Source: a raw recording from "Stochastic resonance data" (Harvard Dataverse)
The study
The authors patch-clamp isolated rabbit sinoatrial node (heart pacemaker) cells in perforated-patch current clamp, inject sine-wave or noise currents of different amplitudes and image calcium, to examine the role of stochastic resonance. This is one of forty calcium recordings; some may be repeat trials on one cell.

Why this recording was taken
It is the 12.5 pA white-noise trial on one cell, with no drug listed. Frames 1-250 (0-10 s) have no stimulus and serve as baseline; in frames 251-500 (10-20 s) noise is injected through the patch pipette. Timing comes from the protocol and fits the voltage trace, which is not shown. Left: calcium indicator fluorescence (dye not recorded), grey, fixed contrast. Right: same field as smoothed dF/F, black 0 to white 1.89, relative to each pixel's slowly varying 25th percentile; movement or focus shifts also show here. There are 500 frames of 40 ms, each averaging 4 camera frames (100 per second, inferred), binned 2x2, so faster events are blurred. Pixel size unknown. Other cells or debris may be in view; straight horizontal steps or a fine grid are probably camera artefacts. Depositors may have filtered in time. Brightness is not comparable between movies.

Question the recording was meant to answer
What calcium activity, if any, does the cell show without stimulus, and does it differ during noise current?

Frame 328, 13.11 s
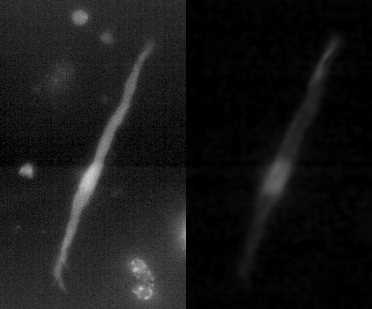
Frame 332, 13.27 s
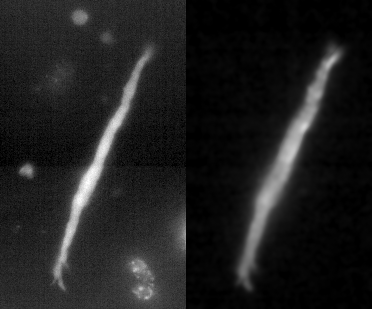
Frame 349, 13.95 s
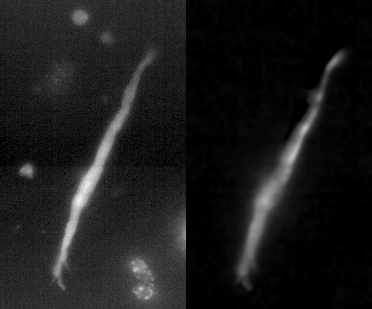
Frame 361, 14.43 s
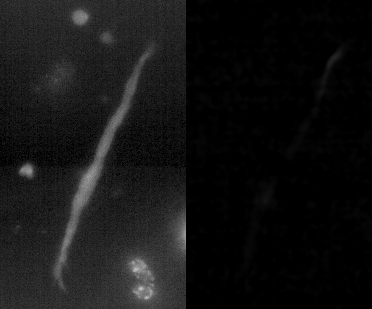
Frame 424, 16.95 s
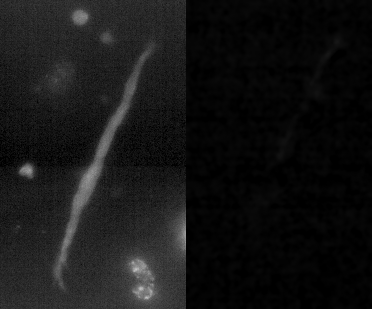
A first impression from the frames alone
Both beats during noise follow a compact, strong local release; the three baseline beats do not. Frames: at 13.11 s a sharp-edged block of calcium fills the width of the middle while the arms are only weakly and evenly raised. The notes record a similar block at 17.19-17.35 s. It leads the cell-wide jump by about 0.15-0.2 s. The feet of the baseline beats (2.04, 4.13, 8.38 s) are much more even. Firing rate shows no gain, so a change in how a beat starts could be the only difference associated with noise. Inference: small depolarizations might recruit coupled ryanodine receptor clusters, or a strong release might supply exchanger current in a cell whose other diastolic drive has weakened. With two beats against three, chance, longer recovery or rundown are adequate alternatives.

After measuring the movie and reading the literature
Focal calcium release precedes both beats during noise
In one recording of one rabbit pacemaker cell, 2 of 2 beats during a noisy injected current but 0 of 3 earlier beats began with a strong calcium release confined to the wide middle of the cell; whether noise caused this is untested, and another trial of the cell has a noise beat without it.

The tests that would show cause could not be run: voltage and current are not shown, this cell has unstimulated beats in only one opened trial, and no channel or exchanger was blocked. What follows is about timing and place.

In recording 596 the three beats before stimulation rise almost evenly: the middle exceeds the arms by 0.05-0.10 dF/F. Both beats during noise start with a sharply bounded release filling the cell's width, 0.46 and 0.39 above the arms (frames). It leads the arms by 80 and 160 ms and the upstroke by 160 and 240 ms. Stable debris and position, and a second, normalised measure, argue against movement and scaling. Widefield averaging over 40 ms may merge several releases into one block, but equally in all beats. The observation is confirmed: 2 of 2 noise beats, 0 of 3 baseline beats, one cell.

Several measurements go against reading this as an effect of noise. The same site releases weakly at baseline, once about 0.24 s before the third beat, and twice more under noise without a beat. Diffuse diastolic release is on average lower under noise. Recording 586, which is the same cell, has a first noise beat with an even foot; the first reader's own refutation condition is met. Its second noise beat starts from strong foci, but at neighbouring rather than identical places, and a third focal event becomes only a partial wave. A later focal event is followed by no beat, so strong release is not sufficient for one. These events follow large beats closely, which points to calcium load. In two other slow-firing cells, 0 of 11 noise beats has a strong block.

Strictly pooled for this cell, 3 of 4 clear noise beats and 0 of 3 baseline beats begin focally (p about 0.11, beats not independent). Recovery time does not explain it, as beats 3 and 5 followed similar intervals, but slow rundown cannot be separated from noise, which always came second.

The nearest paper, the source study (PMC13174630, opened in parts), reports that noise enlarges local releases in dormant cells. Earlier work describes preferred release sites, late large releases before the beat, and larger releases as dormant cells wake. This is a clear new example of a known process. Left as new is only a possible switch from diffuse to focal onset in a firing cell, in one movie. It needs the deposited voltage traces and more unstimulated beats of this cell.

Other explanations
1. Chance variation in beat onset: about 35%. With five beats, the two strongest are exactly the noise ones in 1 of 10 orderings. Baseline hot-spot events favour it. 2. Calcium load or slow change over the trial: about 25%. In 586 the focal events follow large beats after roughly 1 s. Longer recovery alone fails: beats 3 and 5 follow similar intervals (about 4.2-4.3 s) with different onsets; beat peak falls only from 2.24 to 2.06. Rundown cannot be separated from noise, as noise always came second. 3. The membrane depolarizes first and the middle responds first: about 25%, compatible with the others. The arms pass +0.1 about 80 ms before the upstroke in both noise beats, after the middle; voltage is not shown. 4. Movement, focus or display artefact: under 3%. These overlap and do not sum to one.

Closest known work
Nearest: PMC13174630 (opened in parts). Same dataset and cell type; noise enlarges local releases in dormant cells. Left as new: only the focal versus diffuse beat onset in a firing cell, seen in one movie. PMC3695077 (passages opened): 2D imaging of single SAN cells; late local releases are larger than early ones (all: mean area 7.1 um2). Same: local releases precede the beat. Differs: many small releases, no noise. PMC5612473 (passages opened): guinea-pig and rabbit SAN cells; releases occur at specific, preferred locations over several cycles. Differs: regular beating, no noise. PMC8063038 (passages opened): dormant guinea-pig cells woken by beta-adrenergic or cAMP stimulation show larger, more synchronized releases culminating in AP ignition. Differs: drug, not noise. PMC11592670 (passages opened): receptor-cluster hotspot zones in rabbit SAN cells and modelled wavelet propagation. Differs: no beat-onset imaging under noise.

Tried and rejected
Movement or focus: debris constant, centroid shift under 1 px. Display scaling: recomputed from the left panel. Longer recovery: beats 3 and 5 have similar intervals but different onsets. General rise in local activity under noise: not supported, diastolic calcium is lower. General rule across cells: not seen in 589 or 592. In 586 the broad middle window made beat 2 look even; row-by-row analysis and frames showed separate strong foci. My earlier pooling counted the third 586 event as a beat (4 of 5, p 0.07); it is a partial wave, so the strict count is 3 of 4 (p about 0.11). 599 uninformative. Averaging: widefield imaging, 40 ms averaging of four camera frames, binning, possible depositor filtering and row smoothing can merge several releases into one block and hide leads under about 40 ms; they apply equally to all five beats, so they are unlikely to create the contrast between them.

